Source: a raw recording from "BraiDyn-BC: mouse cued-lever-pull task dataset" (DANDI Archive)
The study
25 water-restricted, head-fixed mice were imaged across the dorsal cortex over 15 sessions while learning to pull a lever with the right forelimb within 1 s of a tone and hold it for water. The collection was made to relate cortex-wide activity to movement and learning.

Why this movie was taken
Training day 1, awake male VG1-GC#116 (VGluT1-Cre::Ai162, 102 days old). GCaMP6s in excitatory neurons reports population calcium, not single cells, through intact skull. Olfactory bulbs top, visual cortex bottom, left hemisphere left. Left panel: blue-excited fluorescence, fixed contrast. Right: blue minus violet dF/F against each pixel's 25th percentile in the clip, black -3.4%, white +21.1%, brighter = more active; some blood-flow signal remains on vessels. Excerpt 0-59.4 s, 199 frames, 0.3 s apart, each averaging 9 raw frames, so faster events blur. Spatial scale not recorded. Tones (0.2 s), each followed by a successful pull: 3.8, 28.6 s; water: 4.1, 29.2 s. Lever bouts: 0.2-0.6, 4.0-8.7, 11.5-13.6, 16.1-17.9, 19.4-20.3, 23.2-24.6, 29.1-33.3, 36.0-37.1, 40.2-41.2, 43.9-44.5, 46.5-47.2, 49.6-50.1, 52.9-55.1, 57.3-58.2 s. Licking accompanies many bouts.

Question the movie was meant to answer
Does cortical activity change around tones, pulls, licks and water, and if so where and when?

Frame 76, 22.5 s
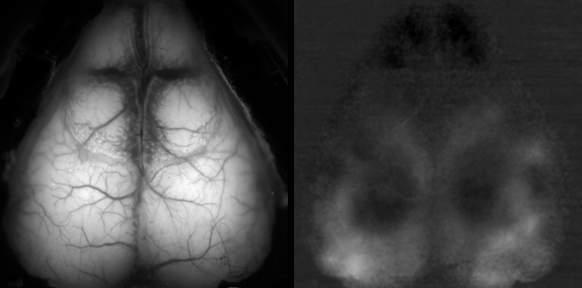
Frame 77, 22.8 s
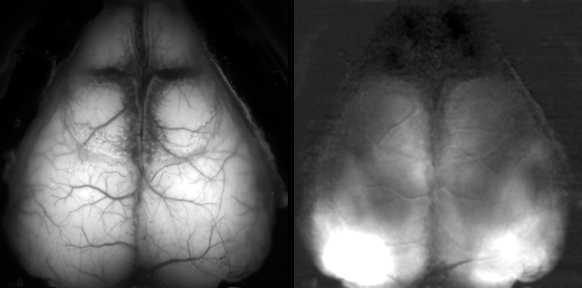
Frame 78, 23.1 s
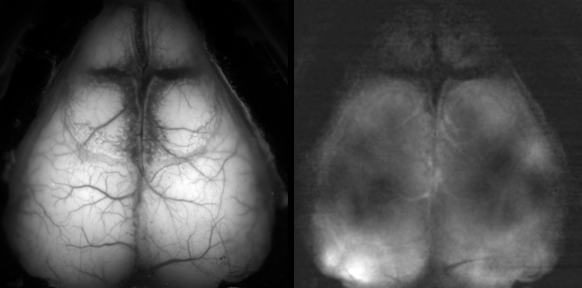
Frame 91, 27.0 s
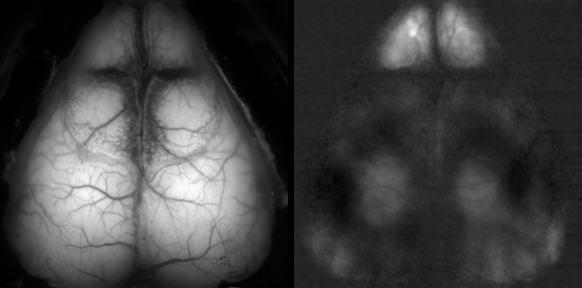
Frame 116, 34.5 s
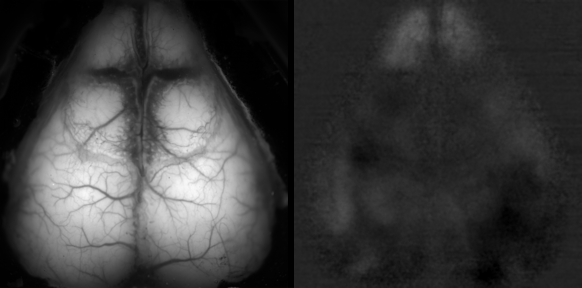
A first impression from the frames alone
Surges sit just before brief lever bouts and may mark a jerk or startle rather than a planned pull. Seen with the supplied times: all four surge frames (0.0, 22.8, 46.2, 49.5 s) start 0.1-0.4 s before a bout (0.2, 23.2, 46.5, 49.6 s). Those bouts last 0.4, 1.4, 0.7 and 0.5 s, among the shorter ones. Inference: one synchronous discharge or startle-like arousal event could produce both the surge and a short involuntary lever displacement. Preparation or a spontaneous arousal shift before a voluntary pull remains possible. Against a fixed link, the notes report that two of three day-5 surges had no pull in the next 2 s.

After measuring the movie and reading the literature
Brief visual-cortex flashes sometimes precede a lever pull
In one mouse, 6 of 9 fully seen half-second flashes at the back of the cortex came within 0.7 s before a lever movement (none of the three on one day did), and the records available cannot tell a startle or jerk from a planned pull.

The decisive tests of a jerk or startle - lever speed, video, pupil, EMG - could not be run, and whole sessions were not available. What follows concerns one mouse and three one-minute clips.

The surges are real. Three in this clip are seen whole: for about half a second the back of both hemispheres brightens by 11-20% in the blue panel without violet subtraction, the medial frontal cortex less. A fourth is already fading at 0.0 s. Shift, background light and repeated frames do not explain them. Averaging over 0.3 s blurs duration and order, the display clips the 22.8 s peak, and the excerpt cuts off the first rise. Three surges each appear in the same mouse on days 5 and 7; no such posterior surge appears in three other mice, although two of those have brief multi-region peaks elsewhere.

The reported timing holds: 4 of 4 surge frames start 0.1-0.4 s before a bout. Two of those frames contain the bout onset, so the peak is securely earlier in only two. Ten of 14 bouts have no surge.

Rhythm explains part of this. Random shifting gives p=0.003, but surges fall in gaps and the mouse pulls every few seconds. A late-gap null gives p=0.02-0.14. Matching for time since the last pull leaves p=0.019 here and p=0.010 on day 7, three surges each, uncorrected; day 7 under the late-gap null is p=0.07-0.14. Day 5 goes against the link: 0 of 3, with lags of 1.0-3.1 s. Pooled results depend on the statistic: p=0.31 for summed lags, p=0.03-0.06 for the count within 0.45 s at the 1.5 s cut, 0.10-0.15 at 2 s. A surge does not compel a pull.

Jerk, startle or planned pull? Surge bouts tend to be short (p=0.054) with low load (p=0.028), but neither survives restriction to short uncued bouts (p=0.41, 0.18), and neither appears on day 7 (p=0.31, 0.61). Low load speaks against a strong startle in this clip; one day-7 surge bout has that clip's highest load, 2.2, which speaks the other way. Two surge bouts show little forelimb-area activity; the 23.2 s bout is long, with licks and a normal response. I cannot tell.

The paper does not describe these events and states that no aberrant brief activity was seen (Fig. S2 unavailable). Nearest is Steinmetz et al., with brief flashes mostly anterior and without obvious behavioural signs. What is left is a posterior-led case of a known kind. Interictal, saccadic or physiological origin is untested. The next step is session-long detection at 30 Hz against elapsed-time-matched pulls, with eye and lever traces.

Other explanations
(1) Interictal-like discharge causing a jerk (about 10%). For: brief, bilateral, strong; bouts at 46.5 and 49.6 s are short with little forelimb-area activity (1.4, 2.8%); the 23.8 s day-7 bout is 0.2 s long. Against: duration and forelimb differences vanish after matching (p=0.41, 0.19) and on day 7 (p=0.31, 0.37); 23.2 s bout lasts 1.4 s with licks and a normal response; day 5 has no following bout.
(2) Startle or arousal jump (about 12%). For: abrupt and broad; load after the day-7 42.1 s bout is 2.2, the highest in that clip, and the day-5 24.0 s bin is 2.1 (but that bin also contains a tone and a pull). Against: main load is low; no tone precedes main surges; day-7 load does not differ (p=0.61). 2 s bins could hide a twitch.
(3) Ordinary preparation (about 10%). For: medial-frontal rise before non-surge bouts too; licks with two surge bouts. Against: no posterior surge there (mean 2.0-2.7%).
(4) Saccade or blink response (about 8%). For: posterior start, lateralised day-5 surges; V1 responds to saccades in blinded mice. Against: wide day-1 spread. Untested.
(5) Pure rhythm coincidence (about 10%). For: pooled sum-of-lags p=0.31. Against: matched p<=0.02 on two days.
(6) Brief events are common to the dataset: a search of all cortical tiles finds multi-tile brief peaks in two other mice (16130662: 3; 16131133: 5), so brevity alone is not special to #116; the posterior-ROI surge is.
(7) Optical or motion artefact: unlikely.

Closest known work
Nearest: PMC5604087 (Steinmetz 2017, opened, passages): brief, >10% wide-field flashes in some GCaMP6 lines, nearly always bilateral. Same: size, brevity. Differs: theirs strongest antero-laterally, usually weak or absent in visual cortex, >0.1 Hz; Ai162 not in Table 2; no obvious behavioural manifestations. Left as new: posterior-led flashes in one VGluT1-Cre::Ai162 mouse, 3 fully seen per minute, with a possible day-dependent relation to pulls.
PMC5550430 (Rossi 2017, opened, passages): drug-induced interictal events in V1, with pupil and running changes smaller or briefer than in seizures. Differs: induced focus, no lever.
PMC9671502 (Mitelut 2022, opened, passages): self-initiated lever pulls preceded by slow activity, visual cortex least predictive; warns that recent pulls shape pre-pull signals. Differs: no brief posterior surges in passages read.
PMC9534749 (opened, passages): non-visual saccade responses in V1; rival.
PMC9876570 (not opened; abstract): awake ripples and retrosplenial activity; lead only.
PMC12307678 (source, opened).

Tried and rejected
Simple circular shift as sole null: too generous, because pulls are rhythmic and surges avoid bouts; replaced by gap-only and elapsed-time-matched nulls. Load, duration and forelimb response as jerk markers: main-clip differences do not survive matching and are absent on day 7. My first wording that load gave no sign of startle was too strong: one day-7 surge bout has the clip's highest load. Claim that brief events occur only in this mouse: narrowed to the posterior ROI. Motion, background, duplicates: do not explain surges. Searches for an Ai162 epileptiform report found none.

